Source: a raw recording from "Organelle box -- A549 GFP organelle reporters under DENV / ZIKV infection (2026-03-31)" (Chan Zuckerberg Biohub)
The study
Live A549 human lung adenocarcinoma cells, each well carrying one GFP-tagged organelle marker, are imaged in 3D every 6 h on a spinning-disk confocal, in two uninfected wells, a Dengue-infected well and a Zika-infected well.

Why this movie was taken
It is one field of many in a survey of organelles under infection, not chosen for what it shows. This is the Dengue condition, well C6 (9 fields filmed with this marker; fields may overlap and are not independent replicates). Left: GFP-tagged RAB11A, marking recycling endosomes, as a maximum projection that may not span the cells' whole depth. Right: label-free phase, one plane, reconstructed from brightfield. Four frames, at 0, 6, 12 and 18 h after the first; filming began a few hours after virus was added, exact delay and dose not given. 0.352 µm per pixel. Display contrast is fixed, gamma 0.7, and the brightest parts can saturate. No correction was made for bleaching, drift or focus. No channel reports which cells are infected, and cells can move, divide or detach unseen between frames.

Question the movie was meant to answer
In a well given Dengue virus, do the RAB11A signal and the cells' appearance change over 18 h, and if so how, relative to uninfected and Zika wells?

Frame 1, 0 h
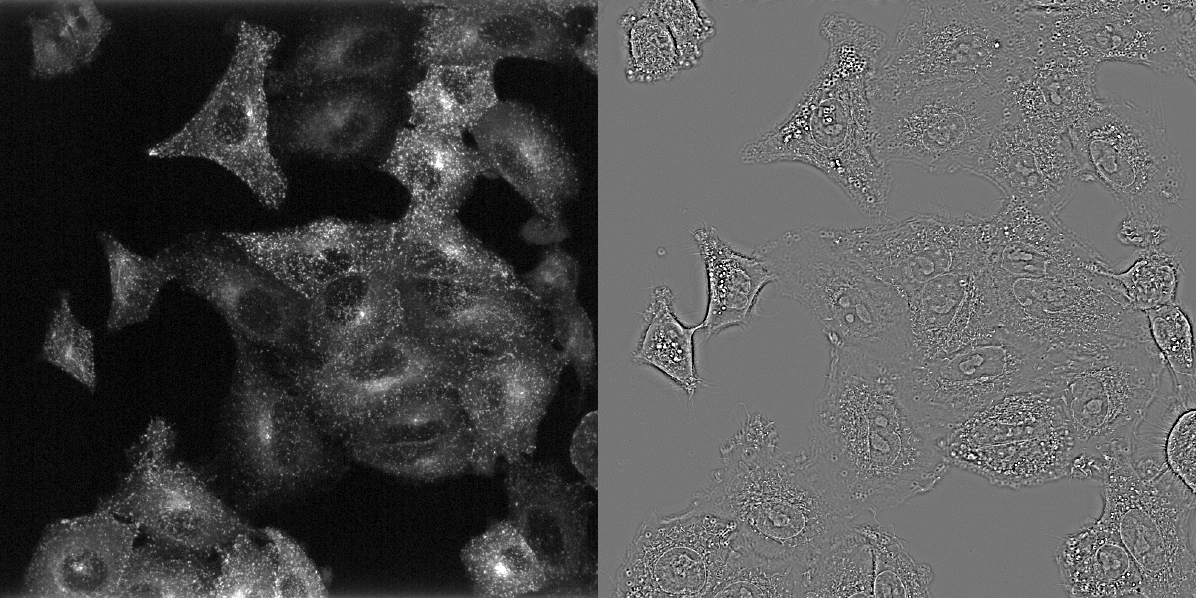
RAB11A is a small GTPase that, when GTP-bound, sits on recycling endosomes and recruits motor adaptors and tethers. Its carriers return internalised receptors such as transferrin receptor to the plasma membrane, shuttling along microtubules between the cell periphery and a pericentrosomal hub. In these A549 cells both pools are visible: RAB11A puncta are scattered through the cytoplasm, and many cells also hold a dense patch beside a dark, RAB11A-poor nucleus, probably the hub around the centrosome. The hazier signal is probably cytosolic RAB11A plus out-of-focus or unresolved vesicles. Brightness differs widely between neighbours, so expression level or cell height must be considered before infection.

Dengue virus enters by endocytosis, fuses from acidified endosomes, replicates on remodelled ER and leaves through the secretory pathway. The experiment asks whether this burden redistributes recycling endosomes or damages cells.

A few hours after virus addition, most cells look healthy: they are spread flat in islands, with intact nuclei, clear nucleoli and granular cytoplasm. A few are compact and vesicle-rich, and one at the field's edge is rounded with fine radiating fibres, either mitotic or detaching. None of this identifies an infected cell; this frame is the starting point for comparison.

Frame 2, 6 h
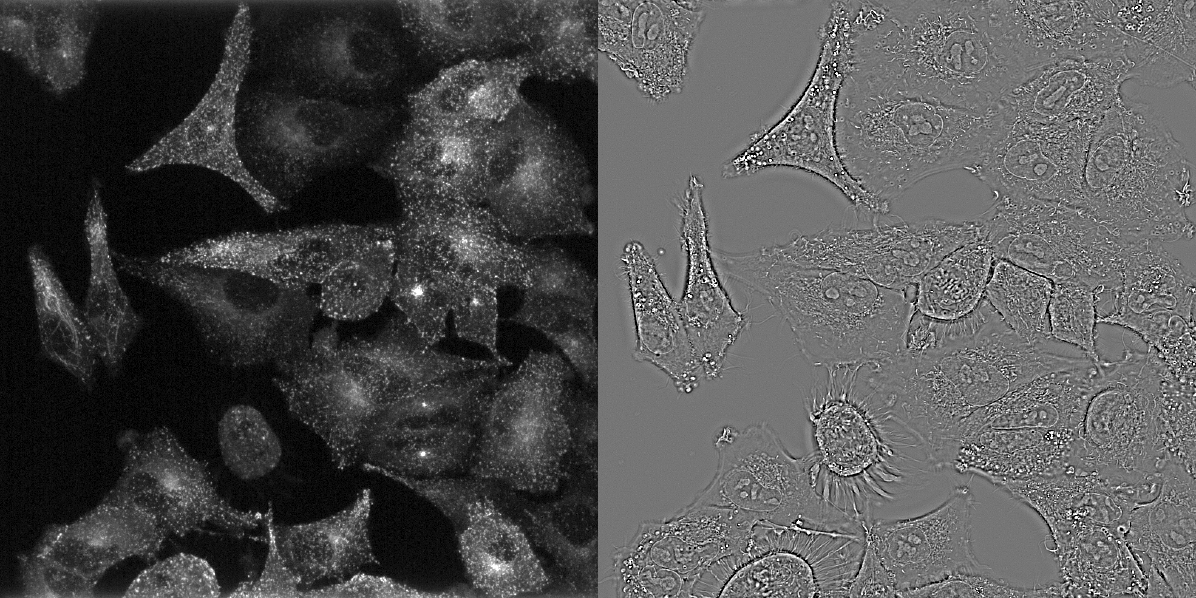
The culture is still growing and moving, with no general collapse of its recycling compartment. Three cells have rounded up while anchored by retraction fibres, which fits mitotic entry better than death because their outlines are smooth, though early detachment remains possible. The isolated one has mostly diffuse RAB11A and no clear hub, whereas the one within the island keeps many puncta and a few central bright spots. Beside it, two small angular neighbours each carry a tight RAB11A focus, probably sister cells re-forming a pericentrosomal hub after an unseen division.

Hubs also tighten without rounding: at the island's lower margin, two closely apposed nuclei, in one binucleate cell or two neighbours, are now flanked by two compact foci where the patches had been looser.

The two free cells beside the island, probably the same pair as at the start, have stretched from about 32 µm to 50–65 µm long. Short RAB11A streaks were already present in them; these are now long lines along the cell axis, probably tubular endosomes or carriers aligned on microtubules.

Elsewhere, puncta and hubs persist in spread cells with intact nuclei. Division and migration could explain most of this without invoking Dengue.

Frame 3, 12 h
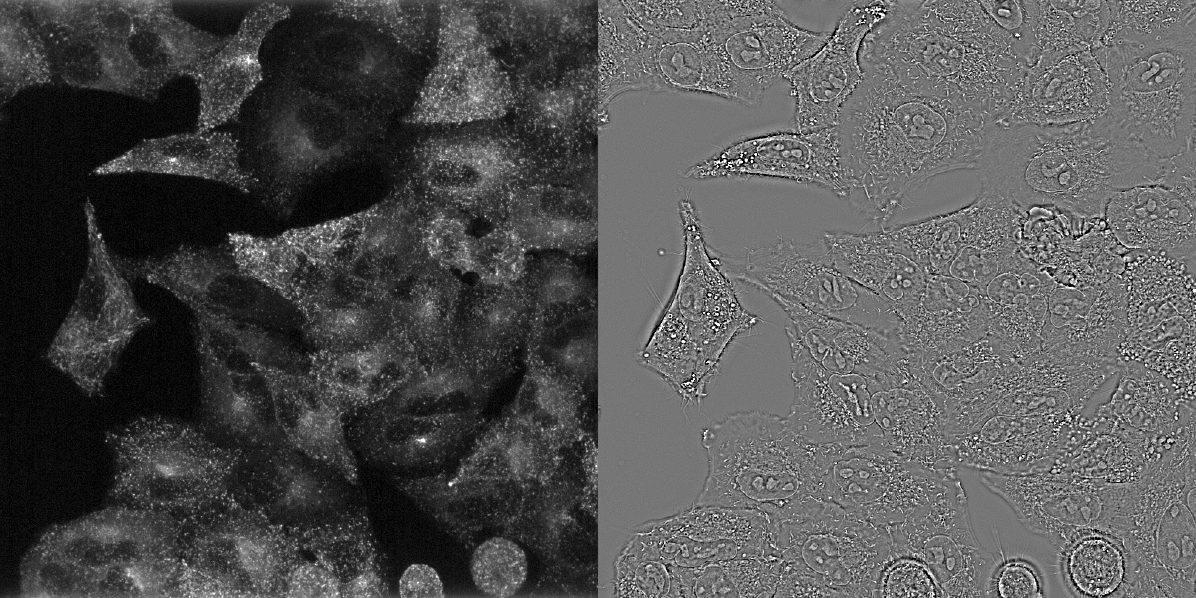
The island is closing its gaps as cells spread and probably divide; cells cover about 79% of the field, up from 73% at 6 h, and their recycling endosomes mostly keep the interphase layout. The isolated round cell and the one within the island are gone, with flat, nucleated cells in their places. This supports mitotic exit, though detachment and replacement cannot be excluded across six hours. Where the small angular pair held tight RAB11A foci, spread cells now carry broader, softer perinuclear patches, as expected if the hub loosens while daughters flatten. Three round, smooth-edged cells at the lower edge are probably entering mitosis.

Two island cells look different. One is crumpled, its surface folded and its RAB11A puncta surrounding signal-free gaps, from vigorous ruffling or early injury. Near it, a flat cell at the island's far side is crowded with round granules around intact-looking nuclei, possibly lipid droplets or lysosomes. Nothing here links either to Dengue.

The two slender free cells have probably drawn together rather than one being lost: their joint outline encloses two vesicle clusters and about as much area and RAB11A signal as both cells had at 6 h. RAB11A still forms lines along them, so the tubules or tracks persist. Elsewhere puncta and intact nuclei argue against widespread damage.

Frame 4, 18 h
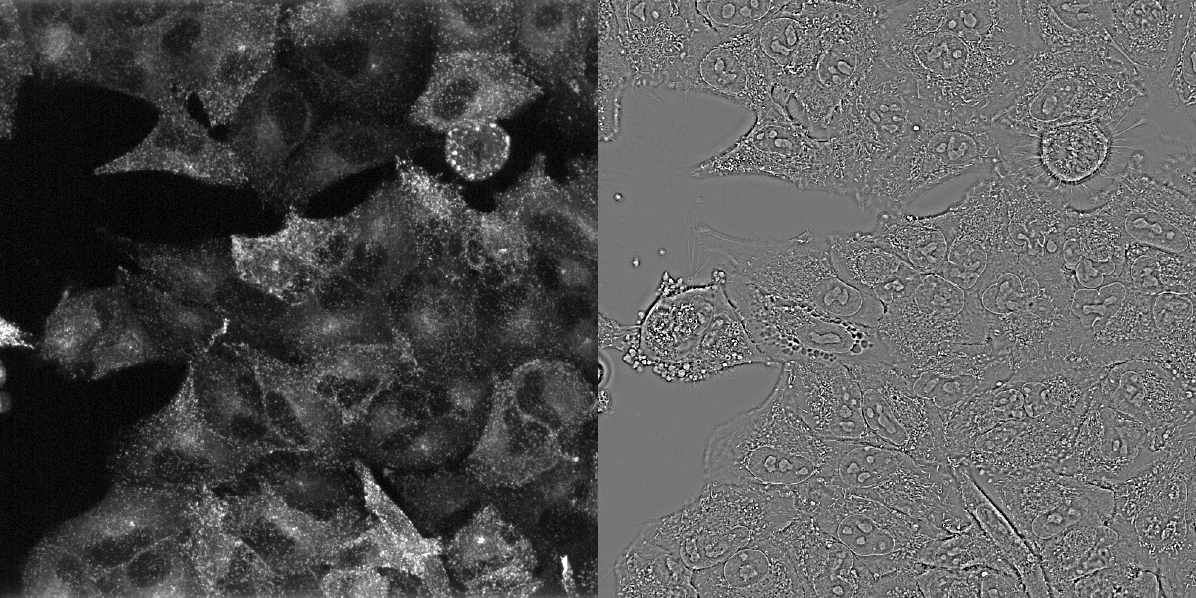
The culture keeps filling in, to about 83% cover, and most cells still hold scattered RAB11A puncta with soft perinuclear hubs around intact nuclei, so 18 h brings no general collapse of recycling endosomes. All three round cells at the lower edge have gone. A slim, RAB11A-rich cell and a compact one with a tight focus now lie nearby, possibly post-mitotic cells, though their lineage is unseen. At the upper gap another cell has rounded on radiating retraction fibres, with coarse RAB11A spots about 1–2 µm across, mostly around its rim. This fits mitosis: in NRK cells, RAB11-positive spheres up to 2 µm wide collect at the cell periphery from prometaphase until telophase (PMC12852427).

The crumpled cell is no longer recognisable; flat RAB11A-bright cytoplasm and lobed nuclei occupy its place, so it either re-spread, favouring transient ruffling, or was lost and replaced.

The clearest stress candidate is at the free side, where two cells, probably the slender pair, have shortened and rounded without losing footprint and are edged with blebs. Their RAB11A is hazier and has lost most of its axial lines, but is about as bright. A neighbour now has round vesicles lining its nucleus. Retraction, early death or infection could explain these; similar blebbing and perinuclear vesicles also occur in single cells of uninfected wells, so neither identifies Dengue.

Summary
RAB11A marks recycling endosomes, whose carriers move along microtubules between the cell periphery and a pericentrosomal hub and return receptors to the surface. At 0 h, A549 cells in open islands show both pools: scattered puncta and, in many cells, a patch beside the nucleus. At 6 h three cells are rounded on retraction fibres, probably entering mitosis. Two small neighbours carry tight RAB11A foci, as expected of new sister cells, and two free cells stretch to 50–65 µm with RAB11A lines along their axes. By 12 h flat cells occupy the places of two of the earlier round cells and gaps are closing. Three more round cells are present, the slender pair has probably drawn together with its lines intact, one island cell is crumpled and another is full of granules. By 18 h cells cover about 83% of the field, from 62% at the start. Another cell has rounded with coarse RAB11A spots, and the free pair has shortened and blebs. Most cells keep intact nuclei and RAB11A puncta throughout.

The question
Cell appearance changes: density rises, rounded cells come and go, and a few cells look abnormal (crumpled or granule-filled at 12 h, blebbing or vesicle-lined at 18 h). RAB11A changes clearly in individual cells, with rounding, elongation and hub tightening, but not across the field. Its mean level in cells is steady, which argues against strong bleaching, and puncta persist. Some hubs look softer at 12 and 18 h, yet compact RAB11A spots per 10,000 µm² of cells number 15, 17, 13 and 17 in order, no steady fall (the count also includes bright clusters such as the last round cell's rim).

Three fields from the two uninfected wells also fill in (to 78–83% cover), contain round cells, and lose compact spots per area (16 to 10, 22 to 13 and 26 to 14), so softer hubs are not specific to Dengue and may follow crowding. One uninfected field has a blebbing cell at 18 h and two have cells with large perinuclear vesicles. A second Dengue field resembles this one, with two blebbing round cells at 6 h and one vesicle-packed cell at 18 h. The one Zika field examined shows clearer injury: two shrunken, RAB11A-dim blebbing cells at 12 h and vacuolated cells at 18 h. So no field-wide Dengue effect on RAB11A or cell shape is detected here. With one well per virus, few fields and no infection marker, a small effect, or one confined to a minority of infected cells, cannot be excluded.

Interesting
1. Rounded cells differ in RAB11A: mostly diffuse in the isolated cell and punctate in the island cell at 6 h, coarse and mostly peripheral at 18 h. Round cells in uninfected wells also range from mottled to rim-spotted. The 1–2 µm rim spots resemble RAB11-positive peripheral structures of mitotic NRK cells (PMC12852427), so mitotic stage is a good candidate, though expression level could contribute. Moderate confidence in the difference, low in its cause. Test with a DNA dye and imaging every few minutes.

2. The slender free pair shows axial RAB11A lines, faint at 0 h, long at 6 h, still present at 12 h and mostly gone once the cells round at 18 h. RAB11A tubules, or carriers on aligned microtubules, may follow cell elongation and support polarised recycling. Moderate confidence. Test with a tubulin label, fast imaging and brief nocodazole.

3. At 18 h a cell beside the blebbing pair has rows of round vesicles flanking its nucleus, with no evident RAB11A rings around them. These could be lipid droplets, swollen late endosomes or autophagic vacuoles. Similar but fewer vesicles occur in uninfected cells, which weakens an infection reading. Low confidence. Test with lipid and lysosome dyes, then stain for Dengue NS3 or double-stranded RNA in infected and uninfected wells.

